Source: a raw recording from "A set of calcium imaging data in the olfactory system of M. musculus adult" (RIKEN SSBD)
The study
The authors use in vivo two-photon GCaMP imaging in adult mice to record sensory neurons, their axon terminals in olfactory bulb glomeruli, and mitral/tufted cells, comparing activity during nasal airflow and during odors.

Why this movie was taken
It is one recording of many, from a series applying nasal airflow at different rates (50, 100, 200 and 300 are listed, probably mL/min) to the same field, anterior4, in repeated trials. This is rate 200, trial 1. GCaMP (variant not recorded; brighter when calcium rises) is in mitral/tufted cell dendrites in glomeruli. Both panels show the same 509 x 509 µm field, 1.99 µm per pixel. Left: fluorescence in gray, fixed contrast, lightly smoothed. Right: dF/F against the mean of 0-9 s, blurred by 4 µm; black no change, red +30%, yellow +80%, white +150% or more, blue -25%, cyan -50%. 104 frames, 0.429 s apart, 3-frame running mean, cover 0.0-44.2 s of a 45 s recording. Airflow times are not recorded; onset near 13 s is only inferred from other sampled trials, and the end is unknown. No motion or bleaching correction; single sniffs are not resolved, and fast flicker or banding may be aliasing.

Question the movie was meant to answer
Does calcium in mitral/tufted cell dendrites change during nasal airflow without a named odor, and if so where, when and in which direction?

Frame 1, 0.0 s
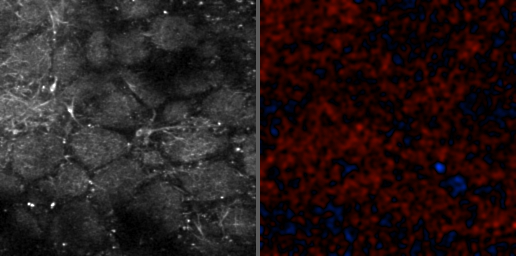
The mitral and tufted cells, the output neurons of the olfactory bulb, are at or near rest here, their GCaMP-filled dendrites outlining a mosaic of glomeruli. Each rounded territory is a glomerulus packed with fine dendritic tufts. The darker seams probably hold unlabelled periglomerular cells, glia and vessels, and the few bright bodies in them, one sending processes into the adjacent glomerulus, are probably superficial tufted cells.

In the mouse, sensory neurons expressing the same odorant receptor converge on a glomerulus and release glutamate onto these tufts, while local interneurons inhibit both the sensory terminals and the tufts. Calcium therefore reports the balance of excitation and inhibition, and can rise or fall. Many olfactory sensory neurons also respond to mechanical force, and airflow alone drives about half of all glomeruli in other work (PMC13116878); trace odor in the air could do the same.

No glomerulus stands out as active yet. Calcium signal is about 3% above the 0–9 s mean across much of the field, in a mottle that ignores glomerular borders, which suggests a start-of-recording effect, such as fast bleaching, rather than selective input. A few small patches sit below the mean, including a spot beside the glomerulus to the bright cell's lower right, too isolated as yet to call inhibition. Ongoing breathing may contribute, but single sniffs cannot be resolved.

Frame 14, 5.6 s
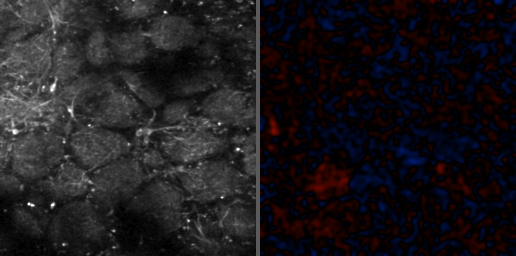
Individual glomeruli are fluctuating at rest, each on its own schedule, well before the inferred airflow onset. Tufts in the glomerulus to the bright cell's lower right, directly below the one that receives its processes, dipped by about 10% at 0.9-1.7 s, mainly in the half nearest the cell, and recovered by about 4 s. A small glomerulus in the lower left then moved from about 5% below the mean at 3.9 s to about 5-9% above it at 4.7-5.1 s, and it is still raised now. Its neighbour above was slightly high while it was low. The anatomy holds still, so tissue movement is an unlikely cause.

Tufts sharing a glomerulus receive common sensory input and, in other work, are electrically coupled, which probably makes them rise and fall together, yet the early dip shows that one part of a glomerulus can swing more than the rest. Breathing, spontaneous input or changing local inhibition could drive this; slow swings may be aliased sniffs. A dip may mean only less activity than average.

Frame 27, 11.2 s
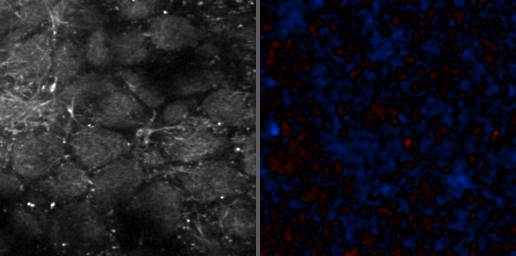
The glomeruli keep changing on their own schedules, still before the inferred airflow onset. The small lower-left glomerulus returns to its mean by 6.4 s, dips about 8% below it at 9.0-9.4 s, then recovers. The neighbour on its inner side was slightly low when it was high, and is modestly high while it dips. That opposition could reflect lateral inhibition, or simply separate inputs or sniff phases.

The near half of the glomerulus to the bright cell's lower right, which dipped near the start, is raised by about 10% at 7.3-9.0 s and low again by 8% now. Because the same tufts swing both ways, their dips probably reflect departures from ongoing activity, perhaps waning input as much as active inhibition. Several glomeruli along the upper part of the field rise together at about 8.6-9.4 s and fade within 2 s, suggesting briefly shared drive, perhaps breathing.

A bright body at the left margin swings from about +13% at 5-6 s to -20% at 10-11 s, either calcium changes in one tufted cell or slight focus shifts; it made similar, quicker swings earlier. Much of the field is now faintly below the mean, without a selective response.

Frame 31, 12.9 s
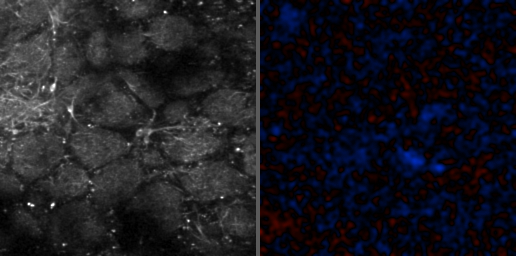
Two small glomeruli flanking the bright, probable superficial tufted cell are below their means just before the inferred airflow onset. The one beneath its cell body falls from about 12.0 s and deepens steadily to -13% at 12.9 s, along with a spot at the edge of the next glomerulus. The small round glomerulus above its processes has been about 5% low since 9 s and sinks only slightly further. A fall confined to particular glomeruli suggests less sensory drive or more local inhibition onto their tufts. It starts before 13 s and is only a little stronger than earlier resting dips. The glomerulus beneath the body shows no such fall before onset in other trials of this field, so it is probably spontaneous.

A spot near the tufted cell's body, raised until 12.0 s, fades as the glomerulus below falls. The glomerulus to the bright cell's lower right, which dipped early in the recording, recovers by about 12.4 s, so it is not part of this decline.

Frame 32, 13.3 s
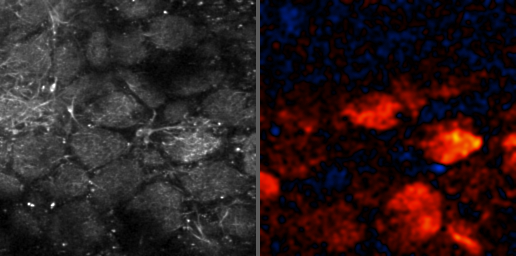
Mitral and tufted cell tufts in selected glomeruli are now strongly excited, close to the inferred airflow onset. Calcium rises almost together in the glomerulus receiving the bright cell's processes, where it is strongest (roughly +45-55%), the large one up and left of that cell (about +25%), a large one in the lower field, parts at both margins, and a bright process near the lower right. Each rise fills a glomerulus and mostly stops at its border, the pattern expected if sensory axons sharing a receptor release glutamate onto common tufts. Mechanosensitivity or trace odor could supply that drive.

Neighbours stay near baseline or only weakly raised. The upper third looks silent, but the raster scan may have passed it before the rise began, and the running mean understates the amplitude.

The small glomerulus beneath the cell body is less depressed now (-13% to -4%), either because its dip was spontaneous and ending or because weak excitation has begun to offset it; the spot at its neighbour's edge remains low.

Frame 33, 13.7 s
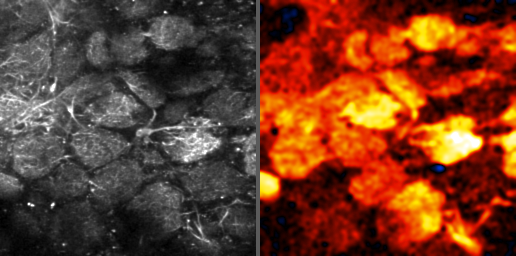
Excitation has now recruited most glomeruli in the field, though not equally. Calcium in the tufts of the bright cell's glomerulus reaches about +150%, and the large one up and left of that cell exceeds +100%. The glomerulus just below that one, and several on the left, go from near baseline to roughly +40-70%. Some of these lie at the same scan height as the early responders, so their lag is probably real: weaker or slower sensory drive, or inhibition delaying their tufts. The running mean makes the rise look more gradual than it is.

Glomeruli in the upper third now respond too, one at about +80%, which fits the scan having passed them before onset.

The small glomeruli flanking the bright cell and a larger one to its lower right stay near baseline, so the drive remains selective. Only the spot at that glomerulus's edge stays low; no broad suppression appears. Such widespread, graded recruitment would fit mechanosensory input from airflow, but trace odor or a sniff change remains possible.

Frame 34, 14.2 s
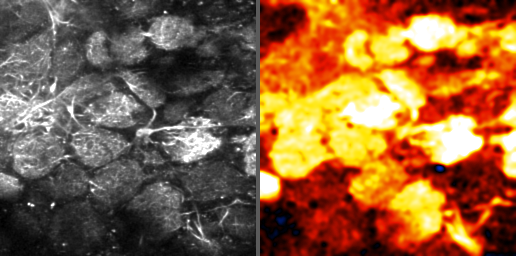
The mitral and tufted cell tufts are being driven harder still, and the glomeruli recruited second are catching up. Calcium in the group on the left, and in the glomerulus below the large one up and left of the bright cell, roughly doubles to about +90-100%. Five territories now reach the +150% display limit and can no longer be ranked: the bright cell's glomerulus, the large one, the strong one in the upper third and one at each side margin. The early responder in the lower field gains less, from about +70% to +100%, so its drive may be levelling off. The running mean still spreads out the rise.

Calcium also climbs, from about +45% to over +100%, in both the bright cell's body and the process linking it to its glomerulus. Excitation has probably spread beyond the tuft, perhaps as spikes invading soma and dendrite.

The small flanking glomeruli rise to about +30%, real but weak drive or partly scattered light from saturated neighbours, while the larger one to the lower right stays near +10%. This near-silence below a saturated glomerulus supports selective sensory input; apart from the persistent low spot, no clear suppression appears.

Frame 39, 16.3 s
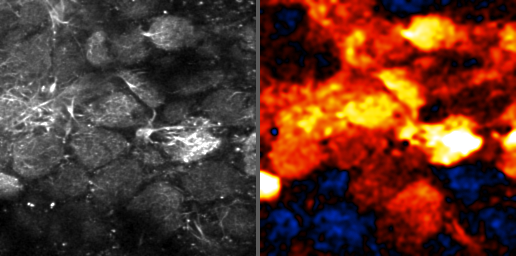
The mitral and tufted cells' broad excitation peaks at about 14.6-15.0 s, then collapses unevenly, while suppression emerges among the weak responders. Calcium in the glomerulus below the large one up and left of the bright cell drops fastest, from about +120% to +20%. The large one itself stays near +80%, while the bright cell's glomerulus and a small one at the left margin remain at the display limit. The bright cell's body stays raised with its tuft. Such different decays cannot be GCaMP kinetics alone; sensory adaptation, presynaptic inhibition or fading airflow probably contributes.

The lower-left corner glomerulus already dips at 14.6 s, while excitation peaks elsewhere. The one beside it, after a brief rise, and the larger one to the bright cell's lower right follow by 15.0-15.9 s, and all reach roughly -5 to -10%, border by border. Interneurons could be inhibiting these tufts, but in odor-stimulated mouse bulb suppressed mitral/tufted calcium nearly always came with less glutamate reaching the glomerulus (PMC8059884), so reduced sensory release is at least as likely. Blood-volume changes or a focus shift could contribute.

The spot that was low before onset, now back near its mean, adjoins one of these suppressed glomeruli.

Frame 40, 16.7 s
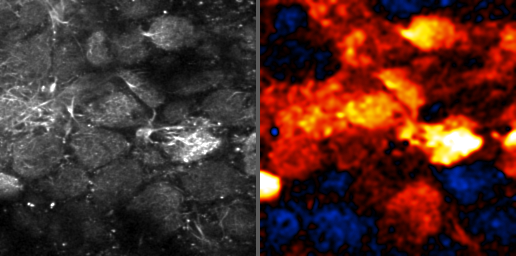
The tufts' excitation keeps draining away, while inhibition, or a loss of ongoing drive, gains ground in a few glomeruli. Calcium in the large glomerulus up and left of the bright cell slips from about +80% to +60%. The neighbour beside it, the group on the left and a small glomerulus in the upper field fall by similar or larger amounts, and the one just below the large glomerulus is down to about +13%. The bright cell's glomerulus and the small left-margin one stay near the display limit, so their drive probably outlasts the others', although slow GCaMP unbinding would also prolong the strongest signals.

The glomerulus to the bright cell's lower right deepens to about -10%, and a large upper-left territory drifts from near its mean to faintly below. The bright body at the left margin falls to -19%, as low as in its resting dips, so a single cell may be losing calcium too. Other suppressed glomeruli hold steady. This uneven pattern favours local circuit effects over a uniform focus or blood-volume change, but cannot separate lateral inhibition from reduced sensory input.

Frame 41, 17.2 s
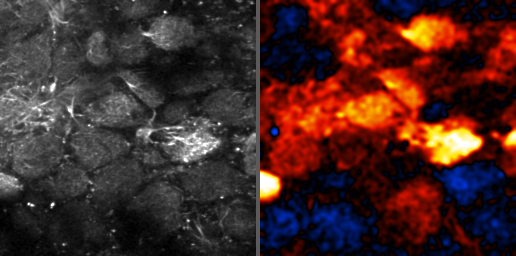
Excitation is still draining from the mitral and tufted tufts, now including the most strongly driven glomerulus, while suppression spreads among weak responders. Calcium in the bright cell's glomerulus drops off the display limit across much of its area, leaving a smaller saturated core on the side away from the cell body; the cell body dims slightly too. The small left-margin glomerulus remains at the limit. The group on the left and the early responder in the lower field keep falling, the latter to roughly +20%.

The small round glomerulus above the bright cell's processes, which had only a fleck below its mean, is now low across most of its area. The upper-left territory and the glomerulus to the bright cell's lower right also sink a little further, whereas a small suppressed one in the left half recovers slightly. Low territories directly bordering a strongly active one would suit interneuron-mediated lateral inhibition, but the upper-left territory has no such neighbour, so reduced sensory drive or longer-range inhibition remains possible.

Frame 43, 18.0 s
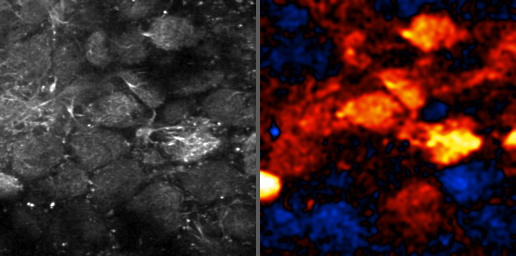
The tufts' excitation keeps fading, more slowly than just after the peak in most glomeruli, while the suppressed glomeruli stay low or deepen. The bright cell's glomerulus is the exception: having stayed at the display limit longest with the left-margin one, it now drops fast, to about +95%, keeping a core near +100% at the end away from the cell body. The group on the left is down to roughly +15%, and the strong upper-field glomerulus and the large one up and left of the bright cell each lose a little, to about +45-50%. The small left-margin glomerulus is still near the limit, and the early responder in the lower field eases to about +17%.

The small glomerulus above the bright cell's processes is slightly deeper, the near half of the one to that cell's lower right reaches about -16%, the deepest of the suppressed glomeruli, and the upper-left territory is low more uniformly. Inhibition that simply tracked active neighbours should be easing as they decline. Its persistence points to slow inhibition or a sustained loss of sensory drive, although GCaMP's slow decay could also delay the visible fall.

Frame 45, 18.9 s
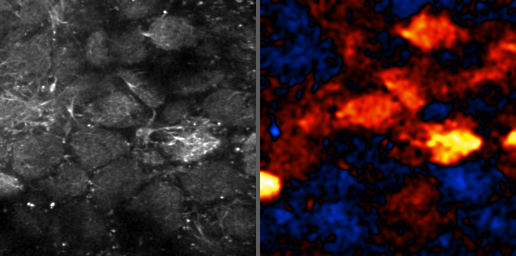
The mitral and tufted tufts keep losing excitation, and inhibition or lost drive now pulls a formerly active glomerulus below its resting mean. Calcium in the glomerulus just below the large one up and left of the bright cell, which passed +100% near the peak and fell fastest, drifts from baseline to a faint, patchy deficit. So the low state is not confined to weak responders. Delayed inhibition or adapted sensory terminals could cause this undershoot; GCaMP's slow decay cannot by itself.

The large glomerulus above it and its narrow neighbour fade to roughly +35-40%, and the left group weakens further. The early responder in the lower field keeps declining, to about +10-13%. The bright cell's glomerulus barely changes and the small left-margin one slips only modestly, which argues against a uniform focus or bleaching loss. Faint deficits also spread through the lower field and right of the small flanking glomerulus, while the already suppressed tufts mostly hold steady.

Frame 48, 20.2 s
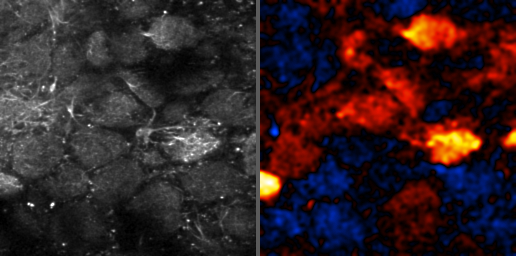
The mitral and tufted tufts are no longer moving as one decaying population: most keep losing excitation while a few regain it. Calcium in the large glomerulus up and left of the bright cell falls steadily to about +23%, its narrow neighbour fades less, and the bright cell's glomerulus drops by about 20 points to roughly +75%. Meanwhile the small oval glomerulus in the upper field climbs from about +12% to +20%, with its brightest part near +45%, and the strong upper-field glomerulus recovers from about +34% to +41%. The early responder in the lower field stays near +10%.

GCaMP decay cannot produce a rise, so the upper-field tufts probably receive renewed sensory drive or less inhibition; aliased sniffing could also contribute. Suppression eases a little in the glomerulus to the bright cell's lower right but persists elsewhere, including the small one above its processes.

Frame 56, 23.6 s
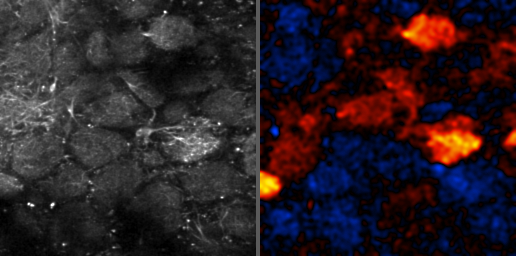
The mitral and tufted tufts fluctuate out of step around a weakening drive, then start to fall together. Calcium in the large glomerulus up and left of the bright cell climbs from about +20% to +30% by 21.5-21.9 s, with a rise in the left group at 21.0-21.5 s and small ones in its narrow neighbour and in the faint deficit beneath it. The strong upper-field glomerulus instead dips, from about +40% to +26%, and regains +38% by 23.2 s, while the bright cell's glomerulus climbs later, from +73% to +94% at 22.3 s. The suppressed small glomerulus above the bright cell's processes stays low throughout. Rises and dips at different moments suggest glomerulus-specific changes in sensory drive or inhibition, or slow breathing aliased at a different phase in each, rather than one shared push.

From 23.2 to 23.6 s nearly all active tufts turn down: the bright cell's glomerulus falls to +60%, the large one to +15% and the early lower-field responder to about +5%, while the deficit beneath the large glomerulus fills in. The small left-margin glomerulus has left the display limit and drops to about +77%, showing that even the longest-lasting response is decaying.

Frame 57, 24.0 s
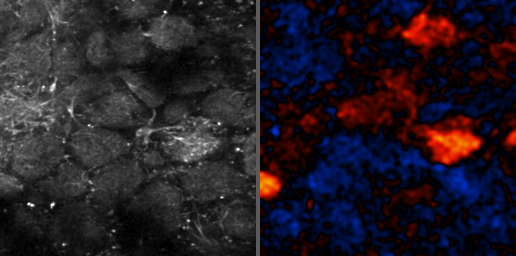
The mitral and tufted tufts lose calcium together in a shared downward step, continuing the fall that has just begun. The strong upper-field glomerulus falls from about +34% to +18%, while the bright cell's glomerulus and the small left-margin one each slip to about +45-50%. The large glomerulus up and left of the bright cell, its narrow neighbour and the left group fade to about +5-13%, and the small oval upper-field glomerulus is back at its mean.

The already low tufts beneath the large glomerulus sink slightly further, and those in the upper-left territory stay low. The fall is proportionally larger in the excited glomeruli, so a uniform brightness loss cannot explain it. Weakening common sensory drive is the likelier cause: a breathing-related trough, adaptation, or airflow ending, which one step cannot distinguish. The suppressed glomeruli do not rebound as their active neighbours fade, again arguing against inhibition that simply tracks those neighbours.

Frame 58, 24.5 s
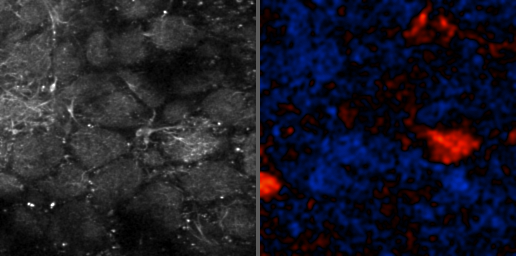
The mitral and tufted tufts lose excitation in another shared step of similar size, leaving few clearly active glomeruli. Calcium in the bright cell's glomerulus and the small left-margin one falls from about +45-50% to roughly +25-35%. The strong upper-field glomerulus drops to a patchy +5%, with much of it near baseline. The large glomerulus up and left of the bright cell, the left group and the early lower-field responder return to their means.

These glomeruli had decayed at very different rates, so their sudden joint fall suggests that a common drive is being withdrawn. Airflow ending is the likeliest reason, because other trials of this field fall at the same moment; the running mean may be stretching a sharper drop.

The lower-left corner glomerulus, suppressed since the peak, returns from about -9% to its mean during the same second, as if the same withdrawal released it. The suppressed tufts beneath the large glomerulus and above the bright cell's processes stay low without rebound. Faint deficits also spread across the upper field, so a small focus or background change may contribute there.

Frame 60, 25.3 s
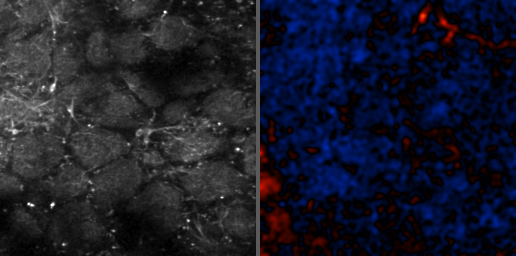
The mitral and tufted tufts complete their shared fall, so the broad excitation is essentially over. Calcium in the bright cell's glomerulus drops from about +20-25% to +5% by 24.9 s, then to scattered strands near its mean. The strong upper-field glomerulus empties too, leaving thin, process-like lines along its edge: perhaps individual dendrites that stay active, or a slight focus shift. Clearing this fast shows GCaMP unbinding did not hold up the earlier slow decay; sensory drive probably continued until now. With no recovery after three falling steps, and the same timing in repeat trials, airflow ending is the likeliest cause.

The small left-margin glomerulus fades only to about +15-20%, while the suppressed one in the lower-left corner overshoots to about +10%. Its reversal as the drive is withdrawn, also seen in the other trials, suggests an offset response: either release from inhibition or recovery of sensory release. Suppression eases to the bright cell's lower right, persists beneath the large glomerulus and deepens slightly above the bright cell's processes. A faint deficit of about 3-5% spreads over much of the brighter tissue, so some background or focus change may add to after-suppression of the tufts.

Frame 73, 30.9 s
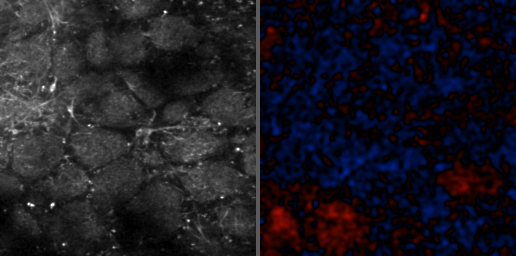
A few tufts now gain calcium after the broad excitation has ended, in a staggered sequence confined to the lower field. The lower-left corner glomerulus strengthens to about +17% by 27 s and stays above +10%, and the one beside it rises more slowly from 25.7 s to about +10% at 29-30 s. The glomerulus to the bright cell's lower right climbs above its mean from about 29 s, reaching only +5-7%. The corner's rise exceeds its own resting swings and stops at its border, so a focus shift is unlikely; that to the lower right does not.

The first two were suppressed during the broad excitation and reversed as it ended, which fits release from inhibition or restored sensory release. The third was suppressed too, but its tufts swung by about 10% in both directions at rest, so its rise may be no more than recovery plus ongoing fluctuation.

Meanwhile the small left-margin glomerulus returns close to its mean by about 28 s, and the upper-field strands fade. The general deficit thins, but the tufts beneath the large glomerulus stay faintly low, so recovery from suppression is also uneven.

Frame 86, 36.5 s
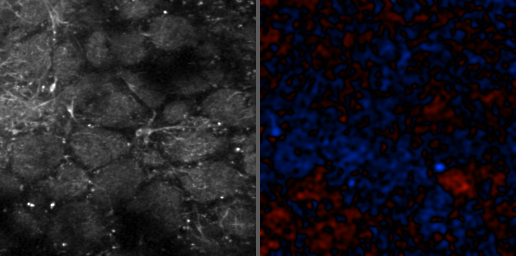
The late excitation in the lower-left is winding down as weak, late activity continues elsewhere. Tufts in the lower-left corner glomerulus fade from about +13% to +6%, and those beside it hold near +10% until about 32.6-33 s, then thin to patches. In the glomerulus to the bright cell's lower right, calcium reaches about +14% by 35.2 s but only on the side nearest that cell, the same part that swung most at rest, suggesting that only some tufts, or one region of the neuropil, are driven.

The small glomerulus above the bright cell's processes creeps to about +6% from 35.6 s. It too was suppressed during the later part of the broad excitation, so delayed release from inhibition is possible. A small lower-left glomerulus edges up by 36.5 s, more like its earlier resting swings.

The tufts beneath the large glomerulus remain low, so suppression does not predict overshoot. The spot beside the still-active patch eases at 31 s and sinks again to about -20% from 32.6 s, repeating its resting fluctuations: either one cell's calcium or slight focus shifts.

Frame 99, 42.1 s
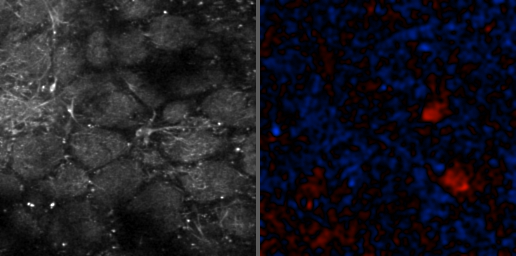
Tufts that were only weakly driven or suppressed during the broad excitation are now the most active in the field. Calcium in the small glomerulus above the bright cell's processes climbs from about +6% to +18% by 37.8-38.6 s, then wavers between +10% and +15%. The glomerulus to that cell's lower right dips to about +7% at 37.3 s and recovers to +14%, still mainly on the side nearest the cell. The third weak responder, beneath the cell body, joins only briefly at 39.5-40.3 s. The bright cell's own glomerulus stays near its mean, so this is not a return of the earlier response.

Beginning more than 10 s after the shared fall, the rise above the processes is too late for simple rebound. Most other trials of this field also show this glomerulus creeping up late, so a slow after-effect of the airflow period is plausible; independent sensory input remains possible.

Upper-left glomeruli and the small lower-left one rise and fade at different times, resembling resting swings. The deficit beneath the large glomerulus shrinks to about 3% by 42.1 s, suggesting its selective suppression is lifting without overshoot. The low spot also weakens.

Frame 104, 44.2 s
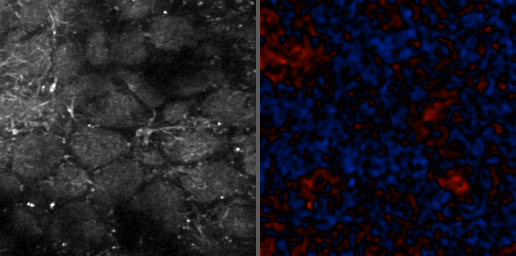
Tufts in a large upper-left territory gain calcium as the recording ends, while the late activity around the bright cell weakens. The narrow glomerulus on the territory's inner side rises first, by 42.9 s, and both are raised from 43.3 s, but only to about +5-10%. That fits new sensory input or a resting swing. However, the dark left-margin body regains its signal at about the same time, so a slight focus shift may contribute.

Calcium in the small glomerulus above the bright cell's processes becomes patchier, at about +9%, and the active patch to that cell's lower right shrinks. The small lower-left glomerulus fades and then returns weakly, as it did at rest. The bright cell's glomerulus stays near its mean.

Overall, the tufts showed strong, selective excitation from about 13 to 25 s, with suppression mostly among weak responders. Repeat trials of this field begin and, at the higher flow rates, end at the same times, which supports an airflow response, although trace odor carried in the air cannot be excluded and the latest activity is only loosely tied to airflow.

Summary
Mitral and tufted cell tufts collect sensory input in glomeruli, where local interneurons also inhibit them; GCaMP reports the net effect. Before about 12.9 s, individual glomeruli fluctuated by about 10% or less on separate schedules. By 13.3 s tufts in selected glomeruli were excited, and by 13.7 s most of the field had joined, graded by glomerulus and peaking near 14.6-15.0 s at or beyond +150% in several.

Excitation then decayed at very different rates. From 14.6-16 s, weak responders fell below their means, to about -10% and at most about -16%, joined by one former strong responder, through inhibition or reduced sensory release. Around 20-23 s the active glomeruli rose and dipped out of step, then fell together from about 23.6 to 25.3 s, probably as airflow ended. The suppressed lower-left corner glomerulus reversed at that moment and reached +17%; others rose later to about +10-18%, at staggered times until the end. A faint deficit lingered, mostly in formerly excited tufts, so focus or background drift is at most part of it.

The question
Largely answered. Tuft calcium clearly changed in both directions. Most glomeruli rose at 13.3-14.6 s, led by the bright cell's glomerulus, the large one up and left of it, a strong upper-field one and one at each margin (13.7 s frame). Suppression was weaker and localized, mainly in the lower field, to the bright cell's lower right, above its processes and at upper left (18.0 s). Most excitation had gone by 25.3 s. Trials at rates 50, 100, 200 and 300 on this field all begin at the same time with similar maps. A second trial at 200 and one at 300 also fall at the same time, whereas at 50 and 100 most excitation has decayed within several seconds. That timing and dependence on rate support airflow as the cause. Without logged stimulus times, breathing or a no-flow blank, trace odor in the airstream cannot be excluded.

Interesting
1. Glomeruli decayed at different rates, yet the remaining active ones fell together at 23.6-25.3 s, as they do in repeats. This could mean common sustained drive with glomerulus-specific adaptation; the sustained part is larger at higher flow. The pattern is clear; the cause is moderately likely. Test with logged airflow of varied duration, breathing records and imaging of sensory terminals.

2. The lower-left corner glomerulus was suppressed from the peak until the shared fall, then overshot within about a second (24.5-27 s). It does this in every trial checked, even at low rates where excitation had mostly gone, so its suppression seems to follow the airflow rather than active neighbours. Reduced sensory release is a good candidate, since suppressed mitral/tufted calcium usually accompanies less glutamate (PMC8059884); long-lasting inhibition is the alternative. Confidence in the pattern is high, in the cause low. Test with terminal and glutamate imaging and local GABA receptor block.

3. The glomerulus beneath the large responder went from over +100% to a patchy deficit by 18.9 s, and two suppressed glomeruli, to the bright cell's lower right and above its processes, became active from about 29 and 35 s. Delayed inhibition or depressed release, then slow recovery, could do this, but the first of the two swung almost as much at rest. Confidence is low. Test with repeated and blank trials, and sparse labelling of individual tufts.

